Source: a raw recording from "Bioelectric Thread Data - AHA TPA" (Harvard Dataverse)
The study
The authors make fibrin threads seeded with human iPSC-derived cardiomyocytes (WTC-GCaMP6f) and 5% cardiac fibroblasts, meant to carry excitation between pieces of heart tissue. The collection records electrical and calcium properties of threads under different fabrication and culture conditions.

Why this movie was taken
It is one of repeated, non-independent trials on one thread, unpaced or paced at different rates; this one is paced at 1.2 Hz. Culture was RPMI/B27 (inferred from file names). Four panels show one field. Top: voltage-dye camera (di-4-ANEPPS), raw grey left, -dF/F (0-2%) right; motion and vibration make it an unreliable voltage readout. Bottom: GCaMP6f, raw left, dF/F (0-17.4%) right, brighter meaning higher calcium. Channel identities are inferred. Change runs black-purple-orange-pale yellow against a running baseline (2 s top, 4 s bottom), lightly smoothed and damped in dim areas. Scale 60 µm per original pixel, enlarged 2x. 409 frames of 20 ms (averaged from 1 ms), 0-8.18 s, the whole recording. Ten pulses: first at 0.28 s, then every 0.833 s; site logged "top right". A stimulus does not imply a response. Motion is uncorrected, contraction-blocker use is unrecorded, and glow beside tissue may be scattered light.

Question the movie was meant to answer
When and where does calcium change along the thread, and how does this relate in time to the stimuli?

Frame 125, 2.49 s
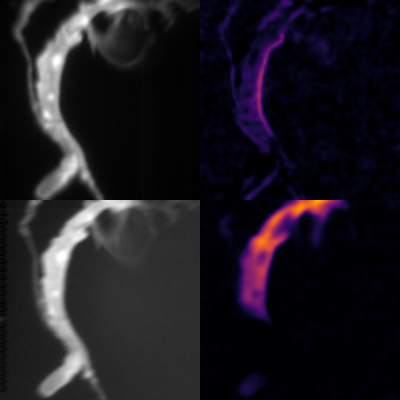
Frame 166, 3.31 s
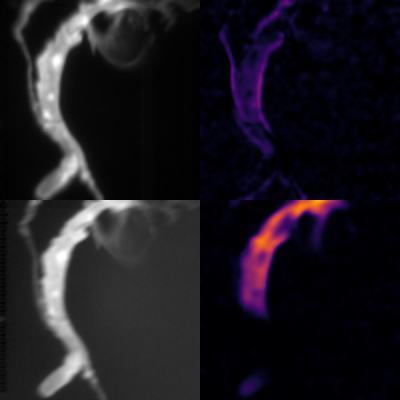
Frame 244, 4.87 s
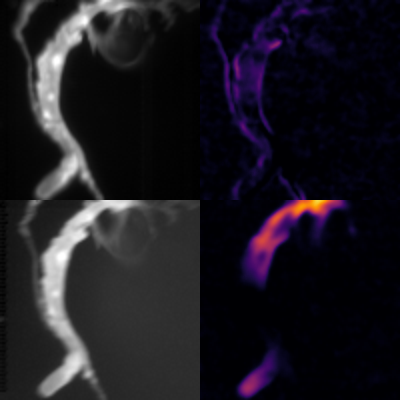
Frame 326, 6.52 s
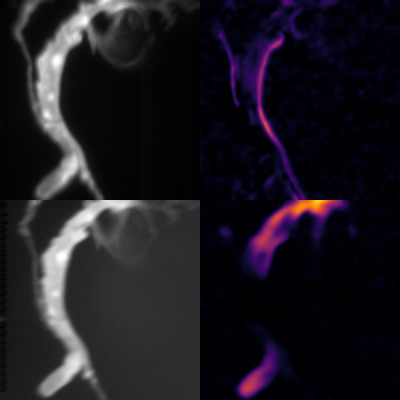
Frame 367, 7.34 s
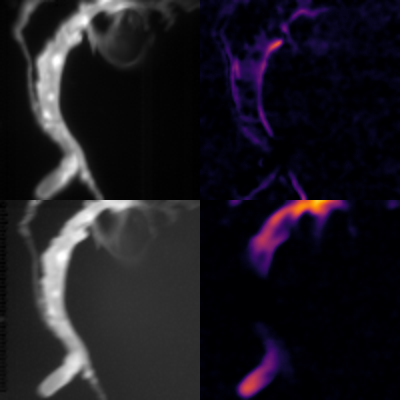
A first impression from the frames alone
The outer strand carries its own, much slower calcium wave. GCaMP6f rises at the same knot at about 1.96 and 6.24 s and climbs to the strand's upper end over 0.7-0.9 s, while paced waves pass in the thread beside it. By the notes' measurements the second climb takes somewhat longer (about 0.9 against 0.8 s from knot onset to upper-end half-height). A repeated start site and direction argue against motion. Spontaneously firing, uncoupled cardiomyocytes are the likely reading. At this speed it could also be a cell-to-cell calcium wave or very sparse electrical coupling, which one calcium channel cannot separate.

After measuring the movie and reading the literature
A side strand beats on its own timetable
Beside an engineered heart-muscle thread that beats about once a second or faster under pacing, a thin side strand showed only six calcium events in three recordings, each starting at the same knot and creeping up the strand several times more slowly than the wave in the thread.

The cause cannot be settled here: there is no usable voltage signal, no drug test, no staining and no long unpaced recording. What can be settled is that the thin strand does light up on its own timetable. In the main movie its calcium rises in a knot at 2.02 and 6.31 s, then in a patch above it, then at the frame edge, while the thread beats ten times. The signal is in the raw calcium images, far above noise, stays put as it brightens, and survives subtraction of ordinary beats.

Across three paced recordings of this one preparation there are six knot events. All six were followed by the middle patch and all five complete ones by the top; neither upper patch fired alone. Two unpaced recordings show none.

The climb averages 1.2-2.4 mm/s; the thread beside it, measured the same way, runs at 9.5 mm/s. Each patch rises almost in unison, which looks like hopping. That reading is not proven: a steady slow wave seen by three small cell groups through optical blur would look similar, although one through evenly filled tissue would not. The two lags do not scale with distance in the main movie, but are roughly compatible with steady speed in three of five climbs. The 20 ms averaging is too short to create lags of 120-450 ms; spatial smoothing could create the unison, not the order.

The speed is over 100 times published diffusion-driven spread between cardiomyocytes, so weakly coupled excitable cells are the better reading. No front is seen reaching the knot from the thread side. A slow local source fits the 4.3-5.5 s intervals and the lack of fixed latency to thread beats. Against a plain pacemaker, it should have fired in both unpaced recordings and did not (Poisson p 0.018), and intervals lie near whole stimulus cycles (p about 0.025, post hoc). Pacing may therefore promote or occasionally trigger it; so may time or handling, since the tissue's shape had changed between trials.

The record does not mention this and no linked paper was found. Delays between human iPSC clusters are known, as are delays across fibroblast bridges, and earlier fibrin microthreads conducted at 3.7-24 cm/s. What remains is one clear example, in one preparation, of excitable-looking tissue lying beside a well-driven thread without following it.

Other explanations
1. Rare capture by pacing, directly or through the thread (about 28%). For: 0 events in 2 of 2 unpaced movies; intervals of 5.15, 9.05 and 9.94 stimulus cycles (p about 0.025, post hoc, three intervals, one preparation); three of five latencies after the thread beat cluster at 0.54-0.63 s. Against: latency after the pulse differs (0.07/0.20 s main, 0.44/0.47 s in 019, 0.16/0.13 s in 021), including between two movies at the same rate; no front seen arriving from the thread side.
2. Intercellular calcium or messenger wave (about 5%). Against: too fast for published diffusion-driven spread. Not tested by drug.
3. Mechanical triggering by thread contraction (about 5%). For: absent with few thread beats. Against: no fixed phase to the thread beat.
4. A front from tissue off-frame, out of plane, or too dim to see (about 6%).
5. Motion, scatter, display (about 1%). Against: checks.
On the climb itself, two forms remain open: true waits at gaps, or a near-uniform slow wave sampled at a few cell groups. Lag ratios mid-top to knot-mid are 0.94 and 1.07 in the main movie but 2.00, 2.37 and 2.50 in 019 and 021, against 1.83 for uniform speed. So main-movie speed is uneven along the path; 3 of 5 climbs are roughly compatible with uniform speed.

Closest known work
Nearest: PMC7210299 (opened at search terms): human iPSC cardiomyocytes transferred late form clusters, and passage between clusters delays conduction. Same cell type and idea; monolayer, no isolated slow strand.
PMC6004416 (opened at search terms): human pluripotent cardiomyocytes on fibrin microthreads conduct at 3.7 cm/s (day 7) to 24 cm/s (day 21). Same construct type; no separate slow strand in the passages read. The strand here is at least 15 times slower.
PMC4502285 (opened at search terms): review; rat strands conduct across myofibroblast inserts up to about 320 um with about 30 ms delay. Here the lags are 120-450 ms, and whether they sit at a gap is unproven.
PMC3123623 (opened at search terms): cardiomyocytes joined through fibroblasts; 0.7-6 ms through one, 11 ms through two, synchrony sometimes lost.
PMC7771078 (opened at search terms): calcium spread at 4-9 um/s after ablation; used against rival 2.
PMC10528042 (opened at search terms): fibrin fibres with iPSC cardiomyocytes; more isolated cells act more individually; no calcium maps in the passages read.
Left as new: one example of a nearly silent, very slowly conducting strand beside a well-driven human engineered thread.

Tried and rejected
Motion, drift, saturation, repeated frames: rejected. Scattered thread light: explains only weak glow in step with the thread. Phase-matched beat subtraction in both camera panels: patches in calcium only. Firm claim of a stepped climb: withdrawn, because three blurred point-like groups reproduce near-unison under a uniform wave. Fixed latency to pulse or thread beat: not found. Faint spot near the mid strand late in 019: drifts across the field, floating debris, not counted. Lag against rate or interval (knot-top main 0.70/0.84, 019 0.64/0.64, 021 0.42 s): too few events, and trial conditions unknown. Automated half-rise values far below the knot and the incomplete last top event in 021 discarded. A first script for the below-knot test failed on syntax and was rerun.

